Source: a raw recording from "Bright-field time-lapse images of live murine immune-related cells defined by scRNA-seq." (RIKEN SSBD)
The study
The depositors filmed single live mouse cells in bright field, then isolated each with an automated cell picker and profiled it by single-cell RNA sequencing, which gave its type. One set covers three cell lines (T cell, leukemia, hematopoietic progenitor); the other covers primary blood CD4+ T, CD8+ T and B cells.

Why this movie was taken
It is one of many recordings in a collection pairing label-free images with sequencing-defined cell type; it was not chosen for any event and may be uneventful. It shows one cell typed as the T cell line, imaged in a mixture of the three lines (inferred from the file name). No treatment or control is recorded; medium, temperature and substrate are unknown. Greyscale transmitted light, Nikon Ti2-E, 20x objective, one focal plane; there is no reporter, and brightness is optical contrast that depends on focus. 30 frames, 1 min apart, 0 to 29 min. Field 32 x 32 µm, enlarged 4x to 0.08 µm per pixel, so fine detail is interpolated; contrast is fixed, with no frames dropped or averaged. The crop appears re-centred on the cell in each frame (inferred), so travel across the dish cannot be read.

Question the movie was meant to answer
What do the shape, outline and internal bright-field texture of this cell look like over 29 min, and do they change?

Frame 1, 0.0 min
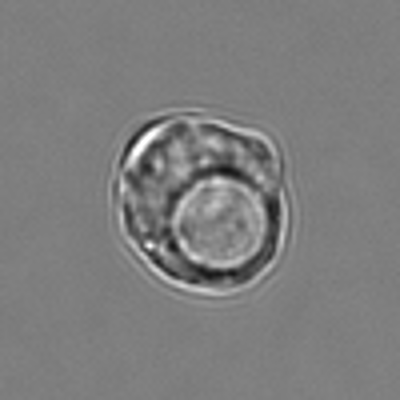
The system is a single mouse T-lineage cell from a proliferating line, typed by sequencing after filming. Such a cell normally packs a large nucleus, mitochondria and vesicles inside a membrane held in tension by cortical actin and myosin. Local changes in that cortex let a lymphocyte round up, bleb or push out protrusions, while ion pumps and membrane traffic control the volume of the cell and its compartments. With no label and no recorded stimulus, the recording asks how far outline and internal texture reveal the state of a cell of known type.

The cell is now compact, about 13 by 15 µm, with a continuous edge and no long protrusion. A shallow bulge on one shoulder suggests uneven cortical tension, and a bright crescent under the neighbouring membrane may be a flattened bleb or a peripheral vacuole. Granular cytoplasm, probably rich in organelles, is pushed around an off-centre, almost perfectly round body about 7.5 µm across. Its smooth interior, nearly as grey as the medium, and its sharp rim favour a large fluid-filled vacuole, although a rounded nucleus could look similar in one focal plane. If it is a vacuole, the cell may be stressed, but the intact outline gives no sign of lysis.

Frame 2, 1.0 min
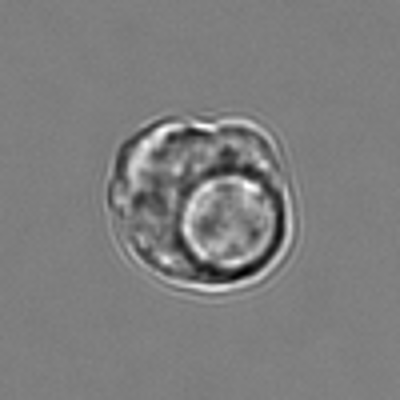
The cell is remodelling its cortex within a minute, so it is alive and mechanically active. The shoulder bulge has spread into a broad lobe, divided from the rest of the cell by a shallow notch, and a small bump has appeared on the opposite flank. Cell width has risen to about 14.5 µm while its height has fallen slightly, so shape is being redistributed without obvious swelling. Actomyosin probably squeezes cytoplasm toward weaker stretches of cortex, as in blebbing lymphocytes, though early ruffling could look similar.

The bright crescent has become a broader, less even band lying inside a dark margin. That fits a shallow bleb better than a fixed vacuole, but does not settle it.

The round body keeps its 7.5 µm diameter and circular outline while the cytoplasm around it rearranges, as expected of a pressurised vacuole or a stiff nucleus. Its interior now looks more mottled, which slightly weakens the clear-vacuole reading, although a focus shift or overlying cytoplasm could add this texture.

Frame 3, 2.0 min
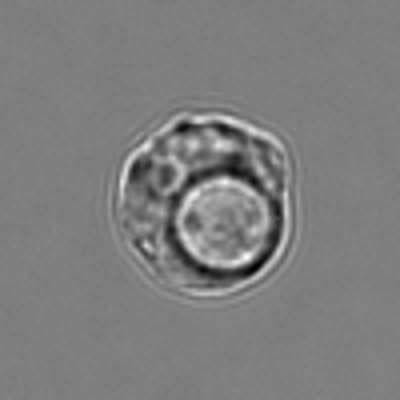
The cell is taking back the protrusions it made a minute ago and pushing out elsewhere, so its cortex is cycling rather than spreading steadily. The notch has smoothed out, the broad lobe has shrunk to a small angular shoulder, and the flank bump has gone. Width falls to about 13.5 µm as height rises to about 14.5 µm, so volume has probably changed little. Actomyosin reassembling under bulged membrane could pull it in this fast, though ruffles folding back would look similar.

The bright crescent has disappeared, which supports a transient bleb or membrane fold over a fixed peripheral vacuole. Near its former place, the cytoplasm shows a ring about 2 to 2.5 µm across, perhaps a vesicle or small vacuole that formed or moved into focus.

The large body stays round at about 7.5 µm. Its interior is still mottled, and one dark patch lies in roughly the same place, but the rest of the pattern is new. The patch alone therefore cannot tell structure inside a nucleus from granular cytoplasm lying above or below a clear vacuole.

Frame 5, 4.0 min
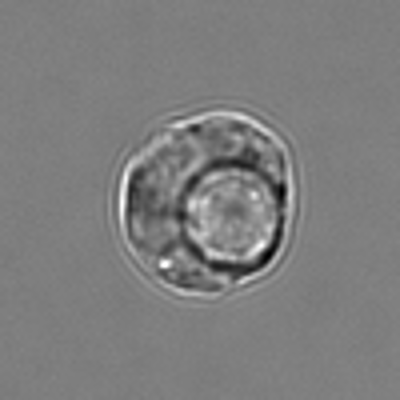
The cell is moving its contents around inside a nearly constant envelope. It is still about 13.5 by 15 µm, but its cortex keeps changing locally. The angular shoulder, still present at 3 min, has rounded off by 4 min, while the opposite flank has flattened and a small notch has opened at the lower pole. Shifting actomyosin tension would explain these changes without net swelling.

The large body stays about 7.5 µm across but has moved nearly 1 µm toward the adjacent membrane, leaving only a thin rim of cytoplasm there. It therefore seems able to shift within the cell, probably pushed by cytoplasmic flow, although a roll of the whole cell could look similar. Its internal pattern carries over in part from 2 to 3 min but is unrelated by 4 min. Fixed internal structure would have to rotate to do this, whereas granules moving above or below the body would do it easily.

The small ring faded by 3 min and is now gone, so that vesicle moved, collapsed or left focus. A bright granule, perhaps a lipid droplet, has shifted about 2 µm along the periphery.

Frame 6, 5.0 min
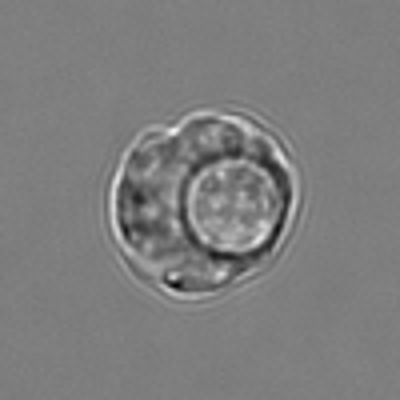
The cell is blebbing or ruffling again, now at several places on its surface at once. A lobe has pushed out where the shoulder was smoothing a minute ago, and a sharp notch separates it from the next lobe. The flattened flank is rounded again and the notch at the lower pole has filled. Width rises to nearly 15 µm with height unchanged, but a flat projection cannot show whether volume rose. Under the new lobe, a second contour lies inside the outer edge, as if membrane had lifted off the cortex and filled with clear fluid before organelles entered, though a folded ruffle could look the same.

The large body has shifted about 0.5 µm away from the lower pole, and cytoplasm around it has widened there, which supports its being movable rather than anchored. It stays round and close to 7.5 µm across while the cortex deforms, but its mottling has rearranged again, so vacuole versus nucleus stays open. The bright granule has moved about 1 µm toward the lower pole, probably carried by cytoplasmic flow.

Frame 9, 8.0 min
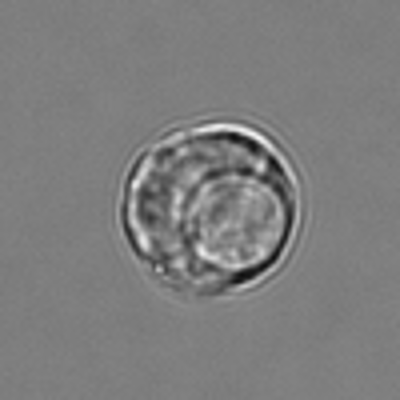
The cell pulls its lobes back in and rounds up, as a cortex regaining even tension would make it do. At 6 min the lobe beside the notch is a pale pocket with few granules, bounded by an inner contour, which favours a fluid-filled bleb over a ruffle. By 7 min the notch has smoothed away, and by 8 min the outline is nearly circular, about 13.7 µm each way. Its projected area is roughly 10% smaller than at 5 min; actomyosin may have drawn the cell taller, though water loss is possible.

The large body stays round at 7.5 to 7.7 µm and moves about 1 µm toward the lower pole relative to the cell, again behaving as a stiff or pressurised object that can be displaced. Its rim has blurred on the cytoplasmic side, and edge contrast has reversed along the far flank, so a tilt or focus change may contribute. The membrane at the lower pole is now faint, perhaps a thin new bleb, but loss of focus could explain it.

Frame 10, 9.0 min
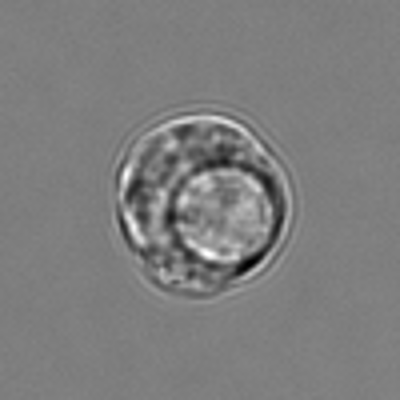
The cell is pushing out again after its brief rounding, and the cytoplasm is following the membrane. At the lower pole, where the edge was faint at 8 min, a low, broad bulge now has a clear margin and granules inside, and it meets the adjacent flank at a shallow notch. This favours the thin new bleb I suspected over simple defocus, probably filled as cortical pressure drove cytoplasm and organelles into it. The opposite pole has also become more domed, while the flank beside the large body has flattened. Height rises by almost 1 µm as width falls by about 0.6 µm, and projected area grows by only about 2%. The cell has therefore mainly changed shape and has regained little of the area lost by 8 min, so it is too early to separate a taller cell from water loss.

The large body stays round at about 7.6 µm and sits about 0.5 µm closer to the cell centre. Its rim is sharp all round again, so the earlier blur was probably focus, tilt or overlying cytoplasm rather than damage. Its interior remains faintly mottled, leaving vacuole versus nucleus unresolved.

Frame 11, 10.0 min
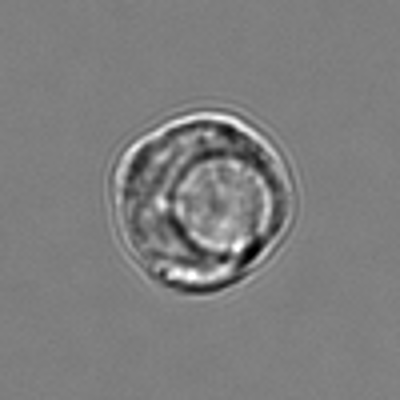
The cell keeps moving its protrusive activity around the surface, drawing the lower-pole bulge partly in while another shoulder fills out. The bulge has flattened into a smoother pole and its notch is shallower, while the shoulder on the far side of the cytoplasm is broader and set off from the dome by a slight dip. Width rises by about 0.7 µm while height barely changes, and projected area grows by about 3%. The cell thus wins back more of the area it lost by 8 min, which fits a reversible shape change better than lasting water loss.

Where the bulge held granules, a bright crescent now lies between a dark inner contour and the outer margin, much like the transient one at 0 to 1 min. It may be a clear fluid pocket under lifted membrane, or a fold left by retraction. My view that organelles had filled the bleb is therefore less secure; they may have withdrawn, or only overlapped it in projection.

The large body, still round at about 7.5 µm, has moved roughly 0.5 µm away from that pole relative to the cell, probably displaced by cytoplasmic flow, although cell rolling could contribute. Its mottling has rearranged again and does not identify it.

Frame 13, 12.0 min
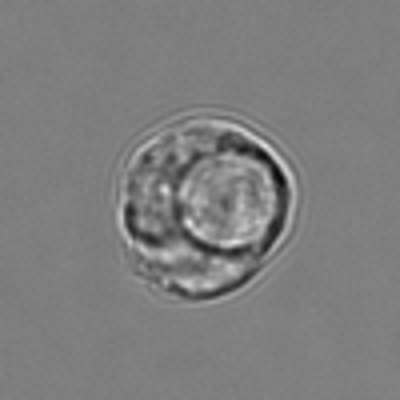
The cell pushes its lower pole out again, and the bulge spreads toward the flank on the cytoplasmic side. By 11 min that pole is more pointed, and the bright crescent has broken into patches among granules. This weakens my idea of a fold left by retraction and fits cytoplasm entering a fluid pocket. By 12 min a dark inner contour and a flank notch set off a broad, paler lobe. Cortical pressure has probably lifted membrane away from the denser cell body, though a ruffle folded under the cell could look similar. The lobe's outer edge is faint and ragged on one side, perhaps thin, moving or out of focus; the cell keeps its size, about 13.5 by 14.5 µm, so nothing suggests rupture.

The large body stays round, at 7.5 to 7.8 µm, and sits about 0.7 µm farther from that pole relative to the cell, as cytoplasm there widens to roughly 4 µm. Its texture changes each minute, and its fine rings at 12 min are probably optical, so its identity stays open.

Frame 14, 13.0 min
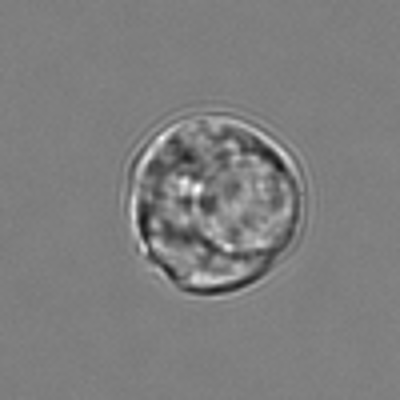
The cell draws in the flank side of its lower lobe and restores a firm edge there, while the rest of the lobe stays out. The margin that was faint and ragged a minute ago is now a continuous, slightly concave contour, and the cell narrows by about 0.5 µm with its height unchanged. This fits actomyosin reassembling under bleb membrane and pulling it back, though a ruffle folding in could look similar; the sealed outline is further evidence against rupture.

The large body has moved nearly 1 µm toward the adjacent flank relative to the cell, thinning the cytoplasm between them. Its rim stays clear toward the lower pole but is lost among granules on the cytoplasmic side. Because the cell's outer edge remains sharp, organelles have probably slid over the body, or the body has tilted or sunk, rather than dissolved. A second bright granule has appeared beside the first, consistent with such mixing or cell rolling. The body's darker interior patches could be overlying material, so its identity remains open.

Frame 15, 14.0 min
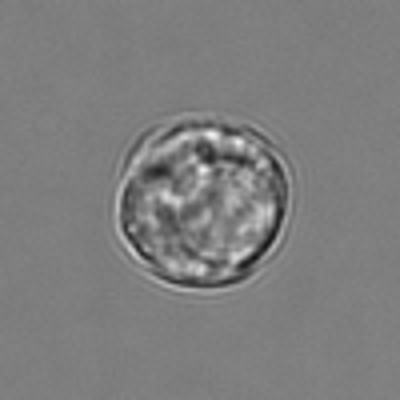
The cell pulls in the rest of its lower lobe and rounds up again, as it did by 8 min. The concave flank is now smoothly convex, and height falls by about 1 µm to 13.4 µm with little change in width, so projected area is about 3 to 4% smaller. Renewed actomyosin tension under the lobe probably drives this, making the cell taller, though water loss or a roll of the cell could contribute. At the opposite pole, double contours have appeared on both shoulders, perhaps shallow new blebs or membrane folds as pressure shifts there.

The cytoplasm between the large body and the lower pole thins from about 3 to 2 µm, as lobe contents are squeezed back. The body's rim is weaker than at 12 min but still traceable nearly all round, about 8 µm across. Its mottling blends into the granular cytoplasm, which overlying organelles or a small focus shift would explain without any change in the body itself.

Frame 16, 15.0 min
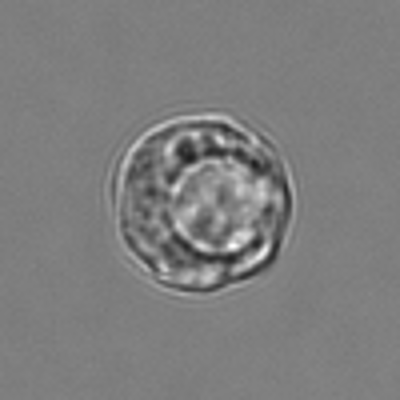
The cell relaxes from its second rounding and starts blebbing again, with its large internal body intact. Width and height both rise by about 0.5 µm, to roughly 14 µm each, so the compact shape at 14 min was again temporary, probably from cortical tension or a roll rather than lasting water loss. A low, pale bulge, set off by a small step on each side, has reappeared at the lower pole. A bright crescent lies under the adjacent flank, as if membrane were lifting off the cortex, though a fold is possible. One shoulder's double contour has smoothed into the dome, while the other's persists.

The large body's rim is strong again over most of its circumference, 7.5 to 7.8 µm across, and the body has moved about 0.5 µm off the flank. Its weaker rim at 14 min was therefore probably a matter of focus, tilt or overlying organelles. Its interior is still mottled, which leaves a nucleus possible. A dark granule or vesicle beside it has shifted about 1.5 µm, consistent with cytoplasmic flow or rolling.

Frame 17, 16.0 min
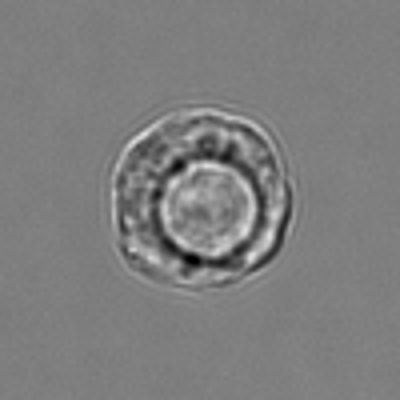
The cell keeps shifting its protrusions around the surface while its large internal body moves toward the middle. The dome opposite the lower pole pushes out about 0.5 µm, and the neighbouring double contour is absorbed into one rounded edge, as if a shallow bleb had filled. The steps beside the lower bulge smooth away. On the flank beside the large body, the bright crescent lengthens and a small notch now marks its upper end, which fits a bleb spreading under lifted membrane, though a fold remains possible. The cell measures about 14.2 by 14.5 µm, too small a rise to show swelling.

The large body moves about 0.6 µm from that flank, so cytoplasm now surrounds it, and its rim is complete at about 7.6 µm. Its interior is smoother than a minute ago and about as even as at 3 and 8 min, so the mottling comes and goes. Organelles passing above or below a clear vacuole would do that, and the body's rim is as strong as the cell's own edge. In live HeLa cells, nucleoplasm and cytoplasm have nearly the same refractive index [PMC6679011], so so strong a rim favours a vacuole modestly; a focus change could also smooth a nucleus. Dark granules sit against the rim, perhaps vesicles or compressed organelles.

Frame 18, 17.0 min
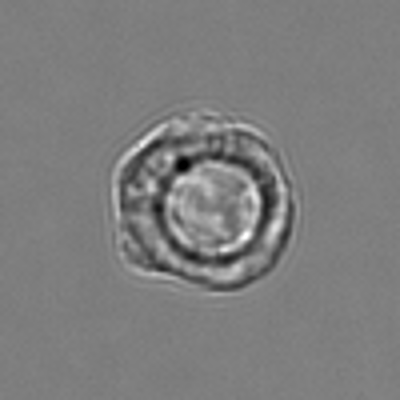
The cell keeps its size, about 14.2 by 14.4 µm, while its cortex breaks the smooth outline into separate lobes. Between the lower pole and the cytoplasm-side flank the edge has turned slightly concave, and a dark inner contour sets off a pale lobe beside it. At the dome, a ragged pale cap sits outside another inner contour. Both fit membrane lifting off contracted cortex as shallow blebs, with pressure finding weak spots in two places, though folded ruffles could look similar. On the opposite flank the notch has smoothed and the bright crescent has faded, so that bleb, if it was one, is probably being reabsorbed.

The large body stays round at about 7.6 µm and shifts less than 0.5 µm. Some mottling has returned although its rim remains sharp, and the pattern is unrelated to that of a minute ago. Structure fixed inside a nucleus should persist unless the nucleus turns, so moving cytoplasm seen through the body is the simpler source, without settling its identity. The dark granule on its lower-pole side has gone, while one on the dome side has darkened, probably organelles moving through focus.

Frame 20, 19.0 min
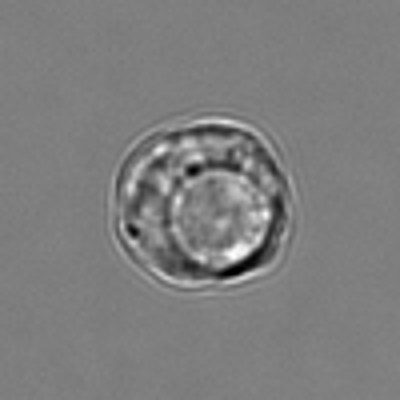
The cell smooths its outline again, its large internal body ending up against the membrane between the lower pole and the adjacent flank. By 18 min the concave stretch has filled and the ragged cap has become a firm edge, as expected when actomyosin rebuilds under shallow blebs, though flattening ruffles could look similar. By 19 min the cell measures about 14 by 13.4 µm. Its projected area has fallen by only about 3%, so this is mostly a smoothing of lobes rather than a contraction like that by 8 min.

The large body holds its place until 18 min, then moves about 0.8 µm within a minute, thinning the cytoplasm toward the lower pole from nearly 3 to about 1.2 µm. Cytoplasm squeezed from the dome could push it, but whole-cell rolling fits too. The dark granule follows its rim, so it may be attached or carried along. The body stays round and now reads nearly 8 µm, but its blurred rim makes true swelling uncertain. The dark crescent outside it may be compressed cytoplasm or refraction, so its identity stays open.

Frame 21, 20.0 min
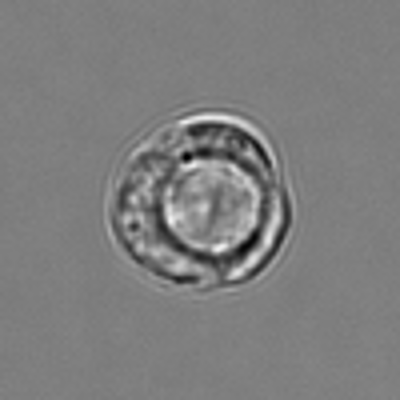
The cell, smooth a minute ago, blebs or ruffles at several places at once, and its large internal body returns to the middle. A pale crescent opens between this body and the nearby flank and lower pole, inside a firm dark margin. Membrane lifting off contracted cortex and filling with clear fluid would look like this, though a fold remains possible. The dome also bulges beyond a step on one shoulder, where the edge is faint and a second contour lies inside it. The cell is about 14.2 by 13.9 µm and its projected area has hardly changed, so these lobes come from redistributed shape rather than swelling.

The large body moves about 1.2 µm inward, and lower-pole cytoplasm widens from 1.2 to roughly 2.6 µm. The dark granule keeps its place on the rim, strengthening the case for attachment or joint transport. The body's sharp rim again measures 7.5 to 7.7 µm, so the larger 19 min reading was probably blur. A dark border now surrounds it despite the extra space, making compressed cytoplasm less likely than refraction. Its mottled interior still does not identify it.

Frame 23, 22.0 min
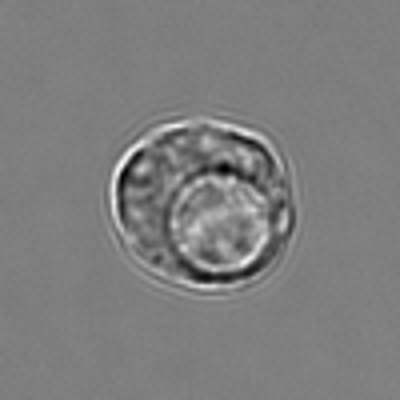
The cell takes back most of its blebs or ruffles while its large internal body drifts toward the membrane again. By 21 min the faint shoulder has a firm edge, a notch sets off the dome, and the cytoplasm-side flank comes to a blunt point; by 22 min these have smoothed. The pale crescent breaks up and shrinks to a small pocket on the flank beside the body, as expected when actomyosin rebuilds and cytoplasm enters a fluid-filled bleb. The cell stays near 14.4 by 13.6 µm, so smoothing needs no clear shrinkage.

The body moves about 0.7 µm toward the lower pole by 21 min, then just over 1 µm toward the lower pole and nearby flank in the next minute, thinning lower-pole cytoplasm to roughly 1.5 µm as it widens opposite. What appears to be the same dark granule has travelled about 2 µm around the rim, so I should soften the fixed-attachment idea: it may slide, or the body may rotate. Whole-cell rolling also fits. The body stays round at 7.7 to 7.8 µm, and its changing mottling still does not identify it.

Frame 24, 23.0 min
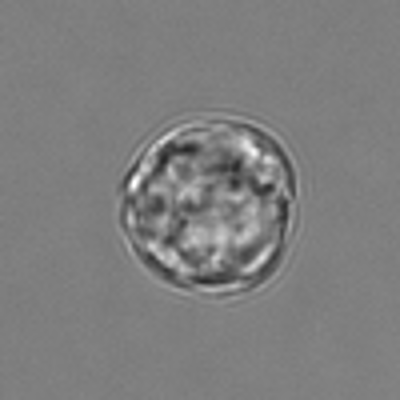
The cell draws in its cytoplasm-side flank and becomes nearly circular, while the boundary of its large internal body almost disappears. Width falls by nearly 1 µm with height almost unchanged, and projected area falls by about 5%, so actomyosin is probably reshaping the cell. A blunt corner on that flank, a small step opposite and bright pockets inside a dark margin suggest shallow blebs or folds at several places.

This loss goes much further than at 14 min, when the body's rim weakened but could be followed nearly all round. Now only a doubtful arc remains near the lower pole, and granular texture covers the rest. Contrast has also reversed along much of the cell's edge, so a focus change or a roll that brings organelles over the body could hide it. So could collapse or emptying of a vacuole or, if the body is a nucleus, envelope breakdown. A sphere this size would hold about 15% of the volume of a round cell, so expelling it as fluid should cut projected area by about 10%. The fall is half that, which makes full expulsion less likely but leaves collapse inside the cell possible. The outline is intact, giving no sign of lysis.

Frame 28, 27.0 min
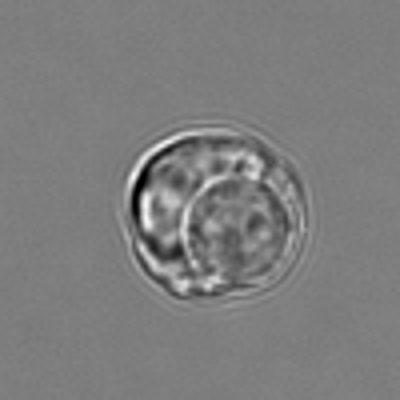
The cell keeps blebbing or ruffling, and a large round body comes back into view with its contrast reversed. Bright crescents spread under the cytoplasm-side flank at 24 min, and a blunt point juts from the opposite flank at 25 min. By 26 min this has been drawn in, leaving an angular shoulder and a narrower cell of about 13.1 by 13.6 µm. Width then recovers to about 14.3 µm as the shoulder rounds, with a low granular bulge beside the lower pole, so this contraction or roll was again reversible.

No rim stands out at 24 or 25 min. An arc appears by 26 min and is nearly complete by 27 min, about 8.2 µm across. Until 22 min the body was bright inside a dark border; now it is darker inside a bright line, while the cell's own edge keeps its usual order, bright outside and dark inside. The same body may have moved to the other side of the focal plane, or this may be another structure, such as a nucleus seen once a vacuole had left focus or collapsed. The returning rim therefore does not show that the first body survived.

Distinct dark spots inside could be nucleoli, and a thin bright line round a darker centre resembles faint internal contours in another cell of this line, so a nucleus is likelier for what is seen now. The strong, opposite rim before 23 min, absent from the sister cells, still fits a vacuole better. Neither is proven without a DNA label.

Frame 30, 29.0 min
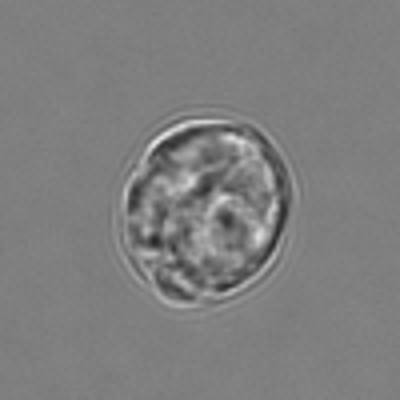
The cell ends the recording still reshaping its cortex. It narrows from about 14.4 to 13.3 µm while lengthening from 13.5 to nearly 15 µm, becoming a tilted oval without clear swelling. The low bulge at the lower pole broadens by 28 min, then by 29 min is a small lobe about 3.5 µm across, with a notch and dark folded texture at its base. Contracted cortex pinching the base of a bleb would look like this, though a ruffle is possible.

The large body is sharply rimmed at 28 min, about 8 µm across, still darker inside a bright line, and one dark spot keeps its place inside from 27 min, as a nucleolus would. By 29 min the rim is lost among granules, leaving a smaller ring around a dark spot, perhaps a nucleolus or vesicle. Rolling, overlying organelles or focus could hide it, but the movie ends before this can be checked.

Over 29 min, outline and texture change every minute, with no division or lysis. Projected area varies by a few percent from minute to minute and averages about 6% less over the last seven frames than over the first twelve. Weaker edge focus may account for part of that, so slight shrinkage is possible but not shown.

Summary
This single mouse T-line cell behaves as a pressurised, contractile envelope around a large, round, movable body. The cortex probably lets membrane lift off as blebs, then actomyosin reassembles beneath them and pulls them in, although ruffling could look similar. Lobes appear within a minute at 1 min, at several sites at 5 min, and at the lower pole at 9, 12, 15 and 27–29 min; most are withdrawn within minutes. In Arp3-depleted T cells a bleb about 3 µm wide expands in some 19 s and retracts in some 32 s [PMC7028084], so frames a minute apart can miss whole blebs, and a lobe lasting several frames may be a series of them. The cell becomes more compact near 8, 14 and 26 min and widens again within one to three minutes, which favours contraction or rolling over lasting water loss.

Until 22 min the body is 7.4–8 µm across, bright inside a strong dark border, and shifts by up to about 1 µm per minute. Its rim weakens at 13–14 min and is lost at 23–25 min. The round body seen at 26–28 min is about 8.2 µm across with reversed contrast, darker inside a bright line. A vacuole best fits the first and a nucleus the second, but one body crossing the focal plane could explain both. The cell neither divides nor lyses.

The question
The movie answers this partly. Outline and texture clearly change every minute. The cell begins as a compact, lobed shape (0 min), becomes nearly circular (8, 14 min), and ends as a tilted oval with a small lobe (29 min). It stays about 13–15 µm across; its projected area varies by a few percent, as in three other cells of this line, and averages about 6% less over the last seven frames than over the first twelve, which focus may partly explain. Inside, granular cytoplasm surrounds a sharply rimmed body from 0 to 22 min; granular texture replaces that rim at 23–25 min, and a rim of opposite contrast follows. The body's internal pattern is renewed almost every minute, so it identifies nothing by itself. One focal plane cannot separate true reorganisation from rolling or defocus, or measure volume. The three sister cells sampled lack this strongly rimmed body, so it is not a usual mark of the line, and these few cells cannot show which features distinguish it from the other lines.

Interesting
1. The body vanishes and a rim of opposite contrast appears, while the cell's own edge keeps its usual contrast. Either the body crossed the focal plane, or a vacuole left view or collapsed and revealed the nucleus (low to moderate confidence in two structures). In live HeLa cells nucleoplasm and cytoplasm have nearly equal refractive index [PMC6679011], so a rim as strong as the early one is more expected of a fluid vacuole. A live DNA dye with z-stacks and a fluid-phase dye would decide.

2. The compact states might be contractile pulses, but only three are clear, their area changes are mostly small, and sister cells vary as much, so no rhythm is shown (low confidence). Faster volumetric imaging with a myosin reporter, before and after ROCK or myosin inhibition, would test this.

3. Lobes return repeatedly near the lower pole. This could mark a weak cortical site or latent polarity, perhaps like a uropod (low confidence, since rolling could bring different membrane there). Membrane and F-actin reporters, with ezrin or another polarity marker and several frames per bleb, would distinguish blebs from ruffles and show whether the site is the same.

